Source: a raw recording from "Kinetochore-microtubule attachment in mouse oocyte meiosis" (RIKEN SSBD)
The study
The authors ask how the stability of kinetochore-microtubule attachments is regulated in space and time during meiosis I in mouse oocytes, including the roles of Aurora B/C kinases, kinetochore phosphorylation and stretching of bivalents (paired homologous chromosomes).

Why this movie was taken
It is one of many recordings behind a figure on Aurora B/C inhibition, not chosen for what it shows, so it may be uneventful. The archive says AZD1152 (Aurora B/C inhibitor) was added 3 h after nuclear envelope breakdown. The frame of addition is not recorded; "AZD" in the file name suggests treatment, but an untreated control cannot be excluded. It is one of two session recordings, probably consecutive parts; the stage at the first frame is unknown. Left: confocal maximum projection of 17 planes, 1.5 µm apart; green, mEGFP-CENP-C (kinetochores); magenta, H2B-mCherry (chromosomes). Right: transmitted light, middle plane. Field 30 µm, 0.119 µm per pixel; 149 frames, about 5.14 min apart, 0 to 761.3 min. Depth is lost in projection, and microtubules are not labelled. Images are smoothed, with fixed contrast; bleaching is uncorrected. Ten frames are missing (black). Whole-field jumps are probably microscope re-centring.

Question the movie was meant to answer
How do the arrangement, shape and movement of chromosomes and their kinetochores change over time in this oocyte, probably exposed to the inhibitor?

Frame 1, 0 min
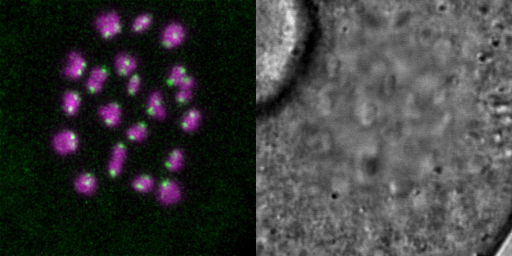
This is a mouse oocyte in meiosis I, whose chromosomes are paired as bivalents: two homologues held together by crossovers and by cohesion along their arms. Each homologue's two sister kinetochores normally act as one unit, so CENP-C should mark two main sites per bivalent. In other work, microtubules self-organise into a spindle without centrioles, and kinetochores gain stable end-on attachments only slowly over hours. Pulling from opposite poles then stretches the bivalents, and Aurora B/C phosphorylation of kinetochores helps release incorrect attachments. If AZD1152 is present, the movie asks how bivalents behave when that destabilising activity is reduced.

About 20 separate H2B bodies can be counted, matching the expected 20 bivalents, all well condensed. They are scattered over roughly 17 by 23 µm with no plate, and their axes point in many directions, which fits prometaphase, although projection could flatten a three-dimensional arrangement. Tension probably differs among them: a few are elongated with CENP-C at opposite ends, as expected if they are pulled both ways, whereas several compact ones carry both signals on one side, which could reflect monopolar orientation or simply viewing angle. The granule-poor cytoplasm around them, with no visible nuclear boundary, is consistent with nuclear envelope breakdown having already occurred.

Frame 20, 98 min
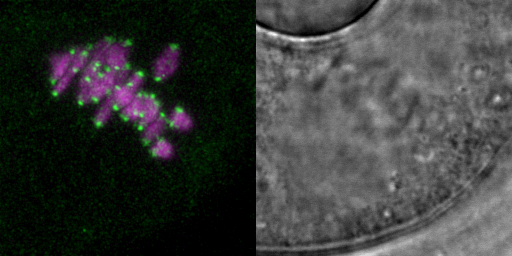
The spindle has become bipolar and is now orienting, stretching and gathering the bivalents, which marks progress from prometaphase towards metaphase I. Orientation comes first: by 15 min many bivalents already lie parallel, with CENP-C at opposite ends, and by 31 min most share one axis, presumably the unlabelled spindle's. Stretching follows, and by 67 min some are thin rods whose CENP-C ends sit up to about 6 µm apart, against about 3.5 µm for the longest at the start. Homologous kinetochores are therefore probably attached to opposite poles and pulled against chiasmata and arm cohesion.

Congression is slower: the scattered set condenses into an irregular band across that axis, mainly between 31 and 98 min. One bivalent remains displaced towards one pole despite CENP-C at both ends, so bi-orientation alone has not centred it. Many side-by-side signals seen earlier have resolved, through reorientation or a changed viewing angle. If AZD1152 was already present, it did not prevent this; its timing is unknown.

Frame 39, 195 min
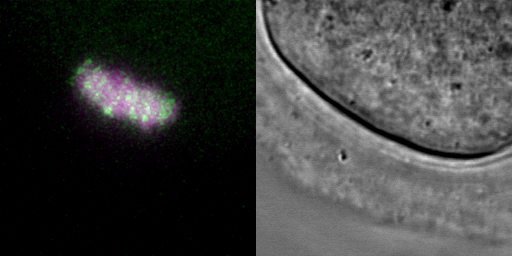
The oocyte enters anaphase I and starts polar-body extrusion, but division fails. The band holds first: the displaced bivalent rejoins it by about 108 min, and the H2B extent along the spindle axis stays near 10–13 µm until 139 min, a loose metaphase-like alignment. It then lengthens, slightly by 144 min and abruptly to about 21–22 µm by 154–159 min.

At 154–159 min kinetochores lead groups of chromosomes toward both poles, but stretched H2B with CENP-C at both ends still fills the middle, and by 165 min bridges join the halves. Some homologues have probably parted while others stay linked, through unresolved cohesion or entangled arms. The cortex is notched by 149 min and then bulges; in projection the cortical set seems to enter the bulge at 159–170 min. By 180 min the array has shortened to a two-lobed mass about 12 µm long, and by 195 min one mass of about 13 µm lies beneath a smooth cortex. The bulge has apparently regressed and the chromosomes have drawn back together, although a fragment outside the imaged field is possible.

In other work, oocytes with both Aurora B and C disrupted begin extrusion and then retract the polar body, resembling pan-Aurora inhibitor treatment including AZD1152 (PMC3937256). That fits, but treatment here remains unconfirmed.

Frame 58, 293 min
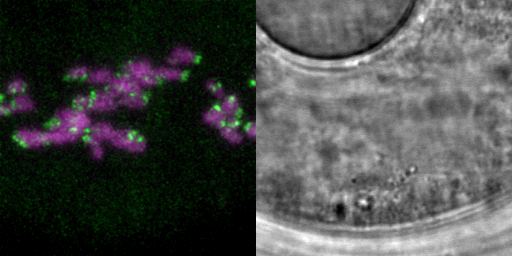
After the failed division, the oocyte keeps its chromosomes together at first, then spreads them along a new axis, probably because microtubules have rebuilt an elongated, meiosis II-like spindle. The mass remains compact, about 10–13 µm long, until about 247 min, when chromosome ends project from it with CENP-C at their tips, as if kinetochores are being pulled. Dispersal is then fast: the array spans about 19 µm at 257 min, with a lone chromosome already beyond one end, about 25 µm at 262 min, with lone chromosomes beyond both, and 28 µm at 267 min. By 278–293 min the mass has broken into clusters spanning the 30 µm field and leaving it. A granule-poor, streaked zone around them fits a spindle excluding organelles.

This is not orderly anaphase: some chromosomes point CENP-C outward, but others remain central, joined, or mixed in orientation. Many CENP-C spots are close pairs, possibly sister kinetochores still together. Uncorrected attachments would explain the lack of a plate and fit Aurora B/C inhibition, without proving it. The large round body nearby is probably not a polar body: a similar one was already beside the chromosomes at the start, before any division, so an inclusion such as a vacuole or an injected droplet is more likely.

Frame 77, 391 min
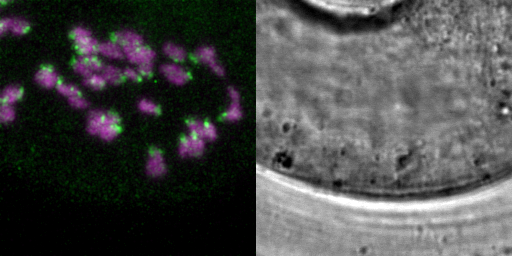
The oocyte stays in an M-phase-like state but does not assemble its chromosomes into a plate. The H2B bodies remain condensed, and the central mass loosens into smaller groups and single chromosomes, most clearly by 339 min. Regrouping keeps changing through 391 min, so this is prolonged, disordered movement rather than one separating wave. Many smaller bodies carry paired CENP-C spots at one end, as expected for telocentric mouse chromosomes whose sisters are still joined. Larger clusters often have CENP-C concentrated on one side, perhaps because microtubules draw several kinetochores toward a shared focus.

From 370 min two bodies at the array's edge extend thin H2B tails toward each other, with CENP-C mainly away from the tails. By 386 min the tail tips nearly meet and faint H2B spans the gap between them, which looks like a thin chromatin bridge under opposing pull, although blur between the tips could exaggerate it. By 391 min the gap is dimmer again and the bodies lie about 7 µm apart rather than 10 µm at 376 min. A residual link that stretches and partly recoils is plausible.

The cortex shows no furrow. The large round body contains no detectable H2B, consistent with an inclusion rather than a polar body.

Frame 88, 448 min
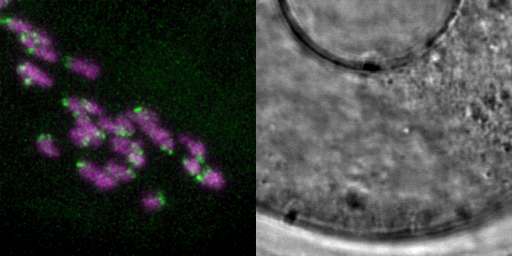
The oocyte remains M-phase-like, and its chromosomes keep being pulled into new groupings without forming a plate or two lasting sets. At 401 min many bodies are slender and roughly parallel, as if under a shared pull, but by 412 min they are rounder and regrouped. By 422–427 min a chromosome-free space several µm wide separates the main cluster from a smaller outer group, with an arch of chromosomes spanning one side at 427 min. It is still open at 432 min, narrows to about 2–3 µm by 437 min and nearly closes by 442 min, so this was not stable segregation, though array rotation could contribute in projection.

By 448 min many chromosomes again lie along one oblique axis, probably the spindle's. CENP-C orientation stays mixed. One rod about 6 µm long carries CENP-C at both ends: a homologue pair still joined, or two overlapping chromosomes. Microtubule force probably persists, but attachments fail to sort the chromosomes. The tails suggesting a residual link persist to about 406 min but are no longer traceable at 412 min, so it is untested whether that link broke or recoiled.

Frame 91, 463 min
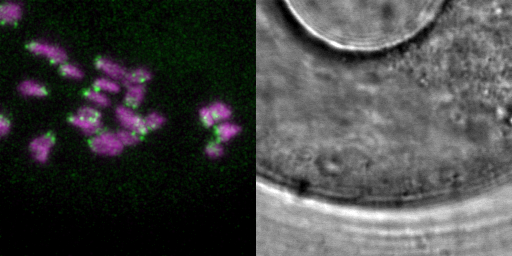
The oocyte still has force acting on its chromosomes, which regroup locally without forming a plate or two ordered sets. A small outer group draws away from the main cluster: the space between them widens from about 1–2 µm at 448 min to about 5 µm at 458 min, then is about 4 µm at 463 min. A similar space closed earlier, so this need not be lasting segregation.

The clearest movement is a lone chromosome joining that outer group. Its centre lies about 7.5 µm from the nearest member at first, then 4–5 µm, then 2–3 µm, assuming it is the same chromosome. Its CENP-C faces the group as it approaches, which fits kinetochore-led transport along microtubules, perhaps toward a shared pole or minor focus; array rotation could contribute in projection.

The long rod with CENP-C at both ends can no longer be identified, so a persistent homologue pair remains untested. The cortex shows no furrow, and no new division attempt is evident.

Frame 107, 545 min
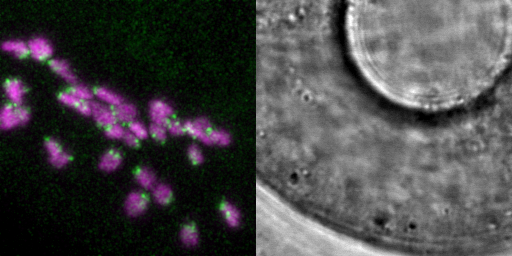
The oocyte remains M-phase-like, redistributing condensed chromosomes along an elongated array rather than building a plate. The clearest ordering is brief: by 489–494 min the compact outer group forms a rosette, with about four and then six chromosomes radiating from a common centre and CENP-C turned inward, as expected around a small microtubule aster. By 499 min it has opened, and by 504 min about eight bodies lie apart from the main mass, still dispersed at 530 min. The focus was therefore probably real but not stable, though shifts of view may expose extra chromosomes.

Meanwhile, the main mass lengthens obliquely, and from about 540 to 545 min a nearly continuous file, mostly only a few micrometres wide, spans almost the whole field, with many chromosomes parallel to it. Single chromosomes lie on its cortical side, several with CENP-C facing the file, as expected if kinetochores engage microtubules there. The view shifts markedly before 545 min, so I cannot tell whether the outer group rejoined or left the field.

At 478–489 min a rod about 5 µm long carries CENP-C at both ends and acquires a waist, suggesting two linked chromosomes under opposing pull. It cannot be identified confidently afterwards, so separation remains unproven. No furrow appears.

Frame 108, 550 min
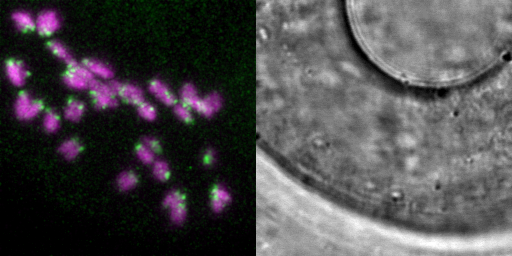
The oocyte remains M-phase-like, and its long chromosome file is loosening rather than tightening into a plate. Most bodies shift together with the cortex and the round body, so much of the displacement is a change of view. Beyond that, the file shortens slightly, from about 29 to 26 µm, and gaps open within it, so its near-continuity at 545 min was transient.

CENP-C orientation suggests a focus near one end. The two outermost chromosomes there turn their CENP-C inward, while the next rod points its CENP-C outward toward them, an arrangement already present at 545 min. Microtubules probably converge in that gap, leaving two chromosomes beyond a pole.

On the cortical side, two touching bodies separate by about 1 µm. A V-shaped body with CENP-C at both tips is no longer recognisable and several single bodies lie nearby; the linked parts may have separated, but rotation or regrouping could explain this equally well. No furrow appears.

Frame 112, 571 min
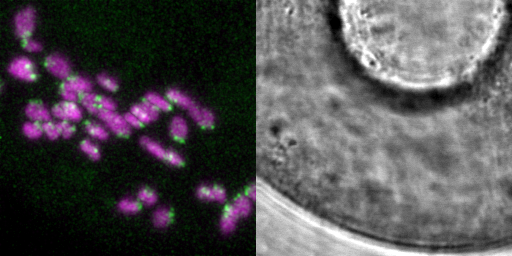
The oocyte remains M-phase-like, its chromosomes still under force but sorted neither into a plate nor into two sets. The clearest sign is a linked pair on the cortical side: at 550 min two bodies lie end to end with CENP-C at the outer tips, at 556 min they form one rod about 4 µm long, and at 561 min an H2B gap opens between them while the tips reach about 5 µm apart. With CENP-C leading both ways, opposing microtubule pull probably overcame a residual link, though whether homologues or sisters parted is unclear. Chance end-to-end contact is also possible, and I cannot identify the halves confidently afterwards.

Meanwhile, the file breaks up and broadens. Cortical-side chromosomes, strung in an arc at 556 min, lie close beside it by 571 min, and many short rods share an oblique axis, probably along microtubule bundles. The 571 min rod is not the earlier pair restored, because its CENP-C lies mid-length and at one end only. An outer group stays apart near the cortex, and no furrow appears.

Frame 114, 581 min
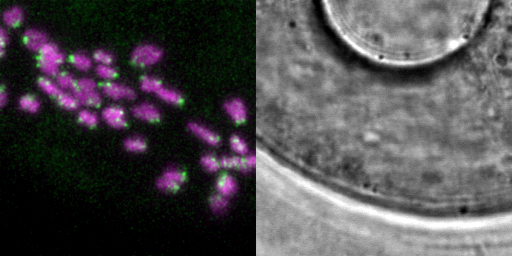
The oocyte is drawing chromosomes out of its main mass toward the outer group near the cortex, probably because microtubules converge there. By 576 min several chromosomes between the two already point CENP-C at this group, whose own CENP-C faces back toward them. By 581 min chromosomes surround it on the visible sides with CENP-C turned mostly inward, the arrangement expected around a pole or minor aster, and similar to the brief rosette at 489–494 min.

Allowing for the shift of view, a slender chromosome and a shorter one seem to travel about 5–6 µm toward the group within five minutes, CENP-C foremost, if their identities are right. A neighbour stays in place, so the pull is selective. This supports a recurring second focus, though its stability is untested.

The long rod seen at 571 min is untraceable by 576 min. Its CENP-C lay mid-length and at one end only, so it gave no firm sign of opposing tension on a linked pair. The main mass remains disordered, without plate or furrow.

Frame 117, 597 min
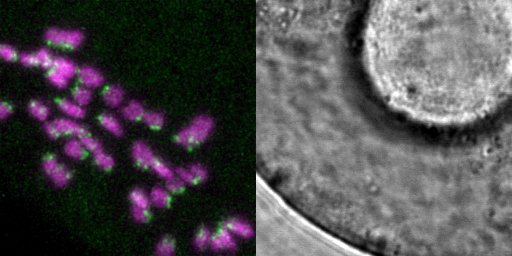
The oocyte is still M-phase-like, and its chromosomes behave as if each is tied mainly to one direction, with opposite orientations mixed rather than sorted. The main mass bunches into tight clusters at 586 min, then by 597 min has opened into many separate short chromosomes along a shared oblique axis. Several neighbours there now carry CENP-C toward the far end of the array, while others beside them face the outer group. Sister kinetochores probably pull together toward one pole or focus, so there is little opposing tension to build a plate.

The outer group's inward-facing arrangement does not hold unchanged: its chromosomes spread into an arc near the cortex by 586 min. At 597 min a compact group again has CENP-C between its members, with a looser group between it and the main mass. My single focus at 581 min may therefore be unstable, or one of several small foci. A large shift of view and a change of focal depth prevent me from tracing individuals. No furrow appears.

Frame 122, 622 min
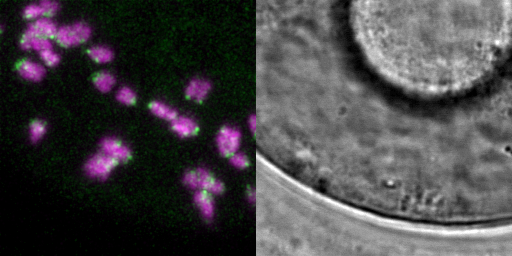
The oocyte remains M-phase-like, pulling its chromosomes into separate clusters joined by a sparse file rather than into a plate. The short chromosomes of the main mass thin out, and by 622 min many are packed at the array's far end. View shifts may hide others, so this is not clearly poleward segregation. Near the cortex at 602 min, several neighbours meet with CENP-C between them, but these groupings soon change. That supports several unstable microtubule foci over my single focus at 581 min.

The best evidence yet for opposing pull on linked chromosomes is a rod about 4.5–5 µm long with CENP-C at both ends, recognisable from 602 through 617 min as it becomes waisted. Persistence makes chance overlap less likely. At 622 min, it could correspond to two bodies divided by a narrow gap or to a neighbouring joined pair about 6 µm long, so separation remains unproven. No furrow appears.

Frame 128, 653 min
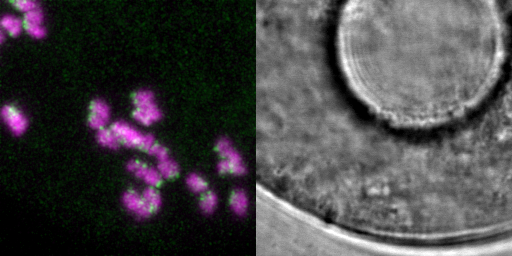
The oocyte remains M-phase-like, and its chromosomes gather into separate groups rather than a plate. The file joining them at 622 min is temporary: it is broken and thinning by 633 min, and between 638 and 643 min the space beside the far group widens from about 2 to 6 µm. It reaches roughly 8 µm at 648 min and 9 µm at 653 min. Relative distance changed, so a shift of view alone does not explain this, although bridging chromosomes could have left the imaged depth.

Meanwhile, the scattered cortical-side chromosomes draw together, and by 648–653 min several form a compact, elongated central cluster. Shared microtubule bundles or foci probably pull them in. A cluster at 638–643 min has CENP-C mostly on its side away from the cortex, suggesting a common pull, but the central cluster stays mixed in orientation, unlike ordered anaphase.

The waisted rod and its possible halves cannot be followed confidently, leaving separation untested. No furrow appears.

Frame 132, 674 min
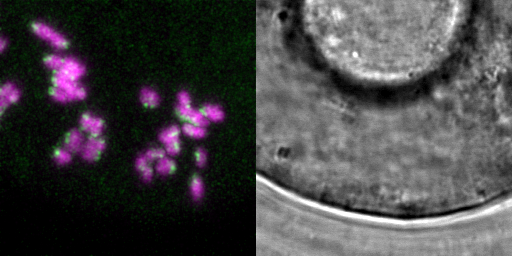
The oocyte remains M-phase-like, and opposing forces now probably split its central cluster in two, so the gathering seen at 653 min was brief. Orientation changes first: by 664 min the cluster has two lobes, with many CENP-C signals on their outward sides, and a chromosome beyond each lobe also carries CENP-C at its outer tip. By 674 min a chromosome-poor space about 4–6 µm wide lies near the cluster's former centre, after allowing for the modest shift of view. Kinetochores pulled toward different foci would produce this locally anaphase-like step, but the unseen moment between prevents firm tracing.

The split is not orderly: at 674 min CENP-C points several ways within the separated groups, and no furrow appears. At one edge, a rod nearly 5 µm long carries CENP-C at both ends. It may be the one-tipped chromosome at that edge at 664 min with its second end revealed, or two chromosomes joined end to end, so linkage under tension is possible but unproven.

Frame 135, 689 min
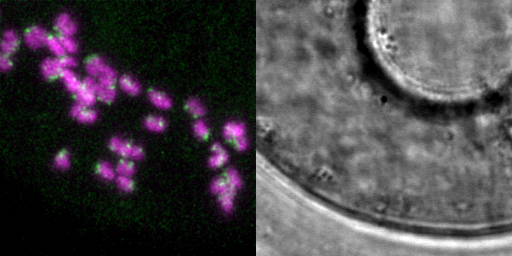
The oocyte remains M-phase-like, and the split seen at 674 min does not last, so calling it a locally anaphase-like step overstated it. At 679 min the groups on either side are compact and the space between them still measures about 4–6 µm. By 684 min two short chromosomes lie in it, and by 689 min a loose file links the loosened main mass to the far group. These chromosomes lie roughly along the file, probably on microtubules spanning the space, though some could have entered from outside the imaged depth.

CENP-C along the file is mixed, with some signals mid-length and others at opposite sides of one small body. That could reflect sister kinetochores pulled apart or simply viewing angle. One chromosome progressively parts from the cortical-side cluster, leaving a space of about 3 µm. Its CENP-C stays toward the main mass, suggesting that it and its neighbours are under different pulls.

The 5 µm rod is untraceable by 679 min, leaving its linkage untested. No plate or furrow appears.

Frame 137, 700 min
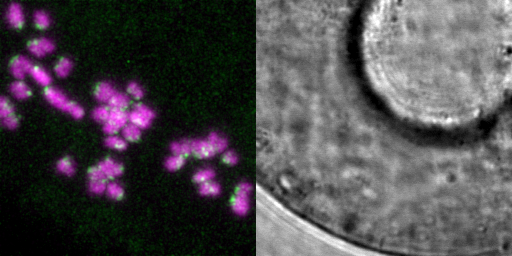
The oocyte remains M-phase-like, and its links between groups break almost as soon as they form. By 694 min the loose file is gone and about 4–6 µm again separates the central cluster from the far group. Some file chromosomes probably joined the central cluster, but I cannot trace each one.

Meanwhile, the main mass divides. Its chromosomes nearest the array's outer end loosen into singles, while the rest compact by 700 min into a rounded cluster with CENP-C spots among its members, possibly around a shared microtubule focus. One short rod between them keeps bright CENP-C at its outward end throughout, as expected for sustained pull toward one side. Beside it, two bodies lying in a V at 694 min appear to line up as one rod of about 5.5 µm. CENP-C marks only its outward end and mid-length, so two chromosomes in tandem fit better than a stretched linked pair.

The cortical-side parting also reverses: that space narrows to about 1.5 µm as the cluster tightens. No plate or furrow appears.

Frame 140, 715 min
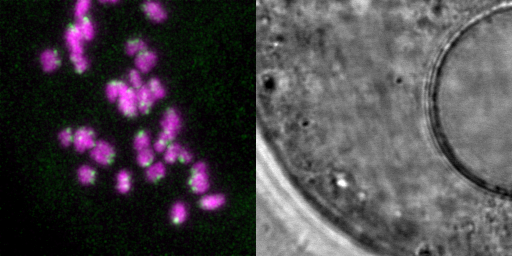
The oocyte remains M-phase-like, and its clusters loosen and regroup without forming a plate. By 710 min the rounded cluster has opened into several short rods, some nearly parallel, with CENP-C at their ends. A shared focus there, which I suggested at 700 min, was therefore short-lived or absent. The cortical-side cluster apparently breaks up too, leaving separate chromosomes with mixed CENP-C orientation that are still scattered at 715 min, as expected if each follows a different microtubule pull.

Meanwhile, the 4–6 µm space to the far group nearly closes by 710 min and remains only about 2 µm at 715 min. Opposing groups thus probably still share microtubules, but the view and focal depth shift and the array may have rotated, so projection could contribute.

The outer file stays joined while changing angle, which favours chromosomes bundled along common fibres. At 715 min two touching bodies carry CENP-C at their outer tips over about 4–5 µm; linkage under tension is possible, but contact alone would look the same. No furrow appears.

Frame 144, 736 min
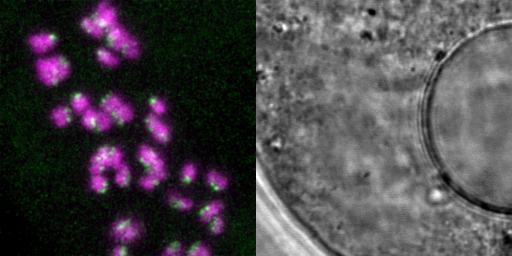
The oocyte remains M-phase-like, and single kinetochore-led moves keep exchanging chromosomes between its clusters. The clearest starts in the outer file: its end chromosome carries CENP-C at the tip facing the main mass at 720 min, then by 725 min a slender one with the same orientation lies detached along that path. By 730 min it is still farther along, about 4 µm from a two-lobed rod that was roughly 7–8 µm away at first. If identities hold, this fits transport along microtubules toward a focus in the main mass. By 736 min it may have joined a new horseshoe-shaped group, but I cannot confirm this.

Meanwhile, the central cluster turns from near-parallel rods into a V, then a loose transverse row. Its mixed CENP-C orientation argues against a plate. The nearly closed space I read as a shared-microtubule link at 715 min reopens to about 3–4 µm by 730 min and persists, so any link was temporary. View shifts limit tracing. No furrow appears.

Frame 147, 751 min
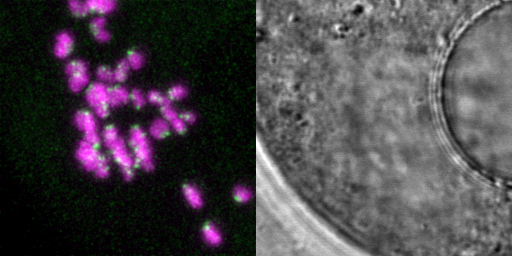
The oocyte remains M-phase-like, and one chromosome now gives a relatively clear case of kinetochore-led travel. It starts end to end with a short rod on the side of the array away from the cortex, beside the round inclusion, with a bright CENP-C tip pointing away from that rod. Their centres stay about 2.5 µm apart through 741 min, then reach roughly 4–5 µm at 746 min and 8 µm at 751 min. If identities hold, CENP-C leads along the array throughout, as expected for microtubule pull. The neighbour does not follow, so the earlier joined appearance was probably contact rather than firm linkage.

The horseshoe group is gone by 741 min, arguing against a durable focus there. A compact, irregular cluster at 746 min gives way by 751 min to near-parallel files about 5–6.5 µm long, probably chromosomes in tandem along microtubule bundles, since CENP-C also lies mid-length. Fewer singles remain beyond them; some may have joined the files, although view and focal depth shift. No plate or furrow appears.

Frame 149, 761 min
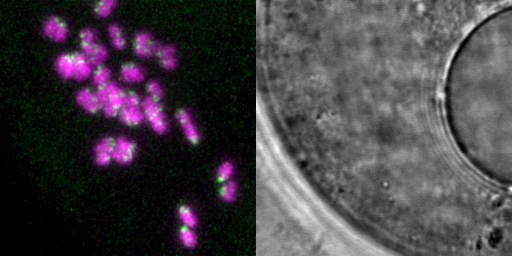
The oocyte ends the recording still M-phase-like, with chromosomes pulled singly and regrouped but never sorted. The near-parallel files of 751 min shorten and break up within five minutes, so any shared bundles holding them were short-lived. By 761 min a small cluster has parted by about 1.5–2 µm from the main mass.

Beyond that mass, a rounded chromosome beside a slender rod keeps CENP-C facing outward through 756 min. By 761 min it is apparently gone and a second body has joined the lone outer chromosome. If they are the same, it travelled about 5 µm, CENP-C first, and the pair now meets with CENP-C between them, perhaps at a minor microtubule focus. Nearby, two chromosomes sit in tandem, each with CENP-C toward the main mass, so a common pull fits better than opposing tension.

The slender rod, about 4.5 µm long, carries CENP-C at both ends and also near its middle, so two chromosomes in tandem are as likely as a stretched linked pair. Persistent force without stable bi-orientation fits Aurora B/C inhibition, though treatment remains unconfirmed.

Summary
In a mouse meiosis I oocyte, microtubules pull kinetochores while chiasmata and arm cohesion hold homologues together; stable opposing attachments and timely loss of linkage allow orderly separation. At 0 min, about 20 condensed bivalents lay scattered without a plate. By 31 min most shared one axis, then they stretched and gathered into a band by 98 min, presumably on a bipolar spindle. The band held, loosely metaphase-like, until about 139 min. Anaphase followed: by 154–159 min kinetochores led groups toward both poles of a 21–22 µm array, but linked H2B still filled its middle, and the cortex bulged around one end. By 180–195 min the chromosomes had drawn back into one mass 12–13 µm long and the bulge had apparently regressed. From about 247 min the mass dispersed along a new axis, reaching 28 µm by 267 min. Condensed chromosomes then moved singly and regrouped until 761 min, with no lasting plate, two-set segregation or new furrow. The round body was probably an inclusion, not a polar body: it lacked H2B, a similar one was present at 0 min, and other oocytes of the set have one too.

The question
The movie answers this partly. Arrangement went from scattered (0 min) to an aligned band (98–139 min), a bridged anaphase-like array (154–165 min), one mass (180–247 min) and a shifting elongated array (267–761 min). Shape changed from compact to stretched bivalents by 67 min, then to many smaller bodies with CENP-C often paired or at one end. Movement changed from shared orientation to individual, often CENP-C-led travel (576–581, 741–751 min). Two other oocytes of the set, whose treatment is also unconfirmed, separated two ordered chromosome groups, at about 180–190 and 283–288 min, so the failed separation was not common to every oocyte. Polar-body retraction and persistent force without sorting fit Aurora B/C inhibition (PMC3937256), but treatment and its timing are unconfirmed and no oocyte is a certified control. Attachments were not seen, and view shifts and projection limit tracing.

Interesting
1. Homologues began separating from a loose band, earlier on the recording clock than in those two oocytes, then recoiled (144–195 min). Anaphase may have started prematurely, or cohesion or chromatin links persisted, though the oocytes may have begun at different stages. Thin H2B tails nearly meeting at 386 min hint that some links lasted. The bridging and rejoining are fairly certain; their cause is not. Securin and cyclin B reporters would time anaphase, while REC8 imaging and inducible REC8 cleavage would test linkage.

2. Chromosomes formed inward-facing CENP-C rosettes at 489–494 and 581 min, seemed to travel CENP-C first toward the second, and each soon changed. The array may contain several unstable microtubule foci. I am moderately confident of kinetochore-led movement, less so of foci. Imaging tubulin with pole markers in 3D at shorter intervals would test this, as would brief microtubule depolymerisation.

3. Long rods with CENP-C at both ends appeared hours after the failed division, one recognisable from 602 to 617 min. They may be homologues or sisters still joined under opposing pull. Confidence is low, because end-to-end contact looks similar. Chromosome-specific centromere labels, REC8 staining and laser cutting of one end would distinguish these.

